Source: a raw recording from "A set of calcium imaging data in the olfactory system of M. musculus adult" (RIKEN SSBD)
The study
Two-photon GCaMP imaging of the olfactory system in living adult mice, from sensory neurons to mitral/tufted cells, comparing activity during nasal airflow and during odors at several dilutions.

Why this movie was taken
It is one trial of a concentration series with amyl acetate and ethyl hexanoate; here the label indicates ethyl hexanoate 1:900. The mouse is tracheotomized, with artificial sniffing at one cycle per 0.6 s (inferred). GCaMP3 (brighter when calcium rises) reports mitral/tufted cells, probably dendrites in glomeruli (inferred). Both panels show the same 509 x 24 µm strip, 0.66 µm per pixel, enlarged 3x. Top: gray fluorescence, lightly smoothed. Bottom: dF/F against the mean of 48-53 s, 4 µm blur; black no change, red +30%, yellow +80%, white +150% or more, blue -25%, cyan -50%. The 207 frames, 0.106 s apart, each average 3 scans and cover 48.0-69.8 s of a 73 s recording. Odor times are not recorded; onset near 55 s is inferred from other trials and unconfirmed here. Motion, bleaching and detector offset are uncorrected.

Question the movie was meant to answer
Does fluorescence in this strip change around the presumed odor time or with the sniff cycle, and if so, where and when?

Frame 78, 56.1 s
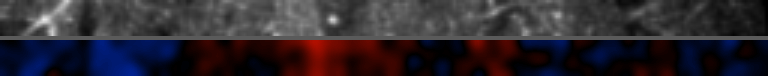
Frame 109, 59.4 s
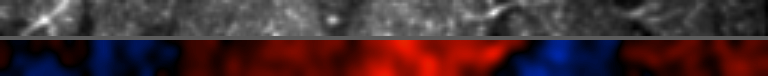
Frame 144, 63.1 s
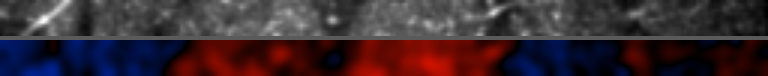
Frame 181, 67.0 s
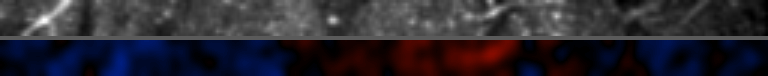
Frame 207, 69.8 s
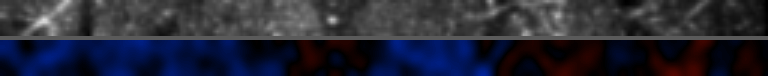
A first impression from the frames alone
Strip-wide calcium surge at presumed odor removal, lasting about two sniffs and skipping one neighboring stretch. GCaMP3 in most mitral/tufted tufts jumps together at 61.3-61.7 s (notes: about 51% at the oblique process, 44% in the candidate), is still high one sniff later at 62.3 s, and has collapsed outside the two odor-raised groups by 62.9 s. The largest rise is where calcium fell most at presumed onset. The tufts beyond the curved process reach only their mean, with a sharp border. A two-sniff burst could be release from inhibition, true offset coding, or a puff of airflow at the valve; the skipped stretch argues against bulk movement. Odor times are not recorded and there is no clean-air trial.

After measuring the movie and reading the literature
Brief calcium burst when an odor probably stops
About when a fruity odor is probably switched off, calcium in the output cells of one mouse's olfactory bulb jumps along most of the imaged strip for about two sniffs, skipping one sharply bounded patch, in both trials with this odor; with another odor the jump was smaller and confined to part of the strip.

What could not be tested comes first: there is no clean-air valve switch, varied odor duration or flow record, so the cause of this burst is open.

The burst itself is real. In the ethyl hexanoate 1:900 trial the oblique process, the neuropil beyond the dark gap and the far end rise together within a sniff of 61.3 s, peaking at 70, 79 and 103%. Their mean reaches 82%, against at most 16% elsewhere in the trial. Across the strip 45 of 63 bins join in; in the 1:100 trial 52 of 63 do. The stretch beyond the curved process only returns to baseline and is spared in both trials. The burst lasts about two sniffs at the left and far end; two mid-strip regions decline more slowly. Lateral motion is excluded by a measure that recovers imposed shifts, and a uniform light step by the unchanged gap at the bright spot. Fine structure at the far end changes somewhat during the burst, so a local focus contribution there is not fully excluded. Averaging three scans blurs timing but could not create the burst.

The timing fits odor removal. In three of three amyl acetate trials on the same strip, driven tufts switch on at 55 s and begin falling at 61.0-61.3 s. Valve times remain inferred.

The burst depends partly on the odor. After amyl acetate the two left regions step up in three of three trials, but reach lower levels, and the far end, strongly driven by that odor, falls. A step in the left regions in all five trials is what a flow transient would give, and also what removal of any suppressing odor would give. The difference between odors is harder to explain by flow alone, though adaptation at the far end could mask a flow response.

Simple release from inhibition is also insufficient as measured. Amyl acetate suppressed the left regions as much or more, yet calcium afterward rose less; the oblique process had already recovered before surging in the 1:900 trial; and the suppressed, spared stretch did not rebound above baseline. Lingering inhibition could reconcile this but is untested.

Two of my own earlier readings did not survive. An apparently constant first-sniff step depended on window alignment, and alignment with sniff phase does not distinguish a neural response from a sampled puff.

OFF responses and rebound are known in mitral/tufted glomeruli, in juxtaglomerular cells and glomeruli and as sniff-by-sniff responses to falling concentration. They were a small minority in the two imaging surveys. What is left is their joint appearance along most of one strip, in two of two trials with one odor, in one mouse. The probable source paper could not be opened.

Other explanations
1. Flow or pressure transient at valve closure, sampled by sniffing (about 30% as main cause, perhaps 50% as a contributor). For: A and B step up at offset in 5 of 5 trials whatever the odor, and rodent olfactory neurons can respond to airflow (established knowledge). Against: step size in A differs by odor, and G rises in 2 of 2 Ehx trials and falls in 3 of 3 Aa trials. A lower flow during odor with an overshoot on return would give dip then surge, and no clean-air switch exists to exclude it. G under Aa could be adapted, which weakens the counter-argument.

2. Falling concentration recruits other glomeruli, or odor lingers in tubing (about 10%). For: longer activity in C and E after Ehx100. Against: A, B and G show no excitation at onset, when concentration rises. Weaker Ehx dilutions were not available.

3. Receptor-level rebound after suppression of sensory neurons: not separable here from bulb circuitry.

4. Motion, focus shift, light leak or display scaling (under 5%). Against: no added lateral shift, spared F and D, repetition in Ehx100. For: G's fine structure changes somewhat during the burst (0.964 to 0.903), though uneven calcium would do this too.

5. Spontaneous burst or arousal (under 3%). Against: onset within about 0.1-0.2 s in both Ehx trials, nothing of the size elsewhere.

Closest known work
Nearest: PMC8474650 (opened), glomerular mitral/tufted imaging in awake mice. Of 500 measurements 28 were on-and-off, 2 off, 2 off then suppressed, 9 suppressed; such dynamics were absent from the input measurements. Same: OFF responses in output glomeruli. Differs: a small minority there. Left as new: a joint burst along most of one strip with a sharply spared neighbor, in 2 of 2 trials of one odor in one mouse.

PMC3578271 (passages opened): two-photon imaging of juxtaglomerular cells and glomeruli. OFF latency follows odor duration; 2% of responding glomerular regions OFF; 4 of 7 odor-inhibited neurons rebounded above baseline. Same: OFF response and rebound. Differs: mainly juxtaglomerular cells.

PMC6397952 (passages opened): mitral/tufted spikes report concentration decreases sniff by sniff, with valve pressure transients minimized. Differs: single units, partial steps.

PMC3610170 (passages opened): warns that sniff bursts at offset can seem to evoke responses in awake mice. Differs: sniffing here is imposed and its period barely changes.

PMC8059884, PMC4219419, PMC5719977 (keyword passages only): no matching burst in the passages read. PMC3027679: abstract only.

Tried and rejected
- Two-part burst (shared first sniff, odor-specific second): withdrawn. Fixed-clock windows gave nearly equal first steps in B (44, 50, 44, 45, 49), but sniff-aligned windows give 65, 59, 34, 40, 51, and second steps in B of 53, 41, 55, 34, 40 are not odor-specific.
- Sniff phase as proof against a valve puff: withdrawn, since a puff is also sampled by sniffing and any sniff-modulated signal peaks there.
- Trial 33 for a weaker Ehx dilution: not in the list.
- Suppression depth as a predictor: correlation of jump with onset dip 0.54-0.79 within trials, but with the last second of odor 0.10 and -0.17 in Ehx trials, and the between-trial order is wrong. The 0.90-0.98 values in Aa trials only reflect driven regions falling.
- Uniform brightness step: rejected for Ehx900, where D does not change.
- Lateral motion: rejected, with imposed-shift control.
- Processing: each frame averages 3 scans (0.106 s) and the display is smoothed, which blurs onset and borders but cannot create a two-sniff burst. The 24 µm strip and 48-69.8 s excerpt hide the rest of the bulb and the true stimulus record. Unsubtracted offset makes dF/F sizes, especially in dim G, uncertain between regions.
- Absolute brightness was not compared between odors: baseline differs up to about twofold between the Ehx and Aa movies.

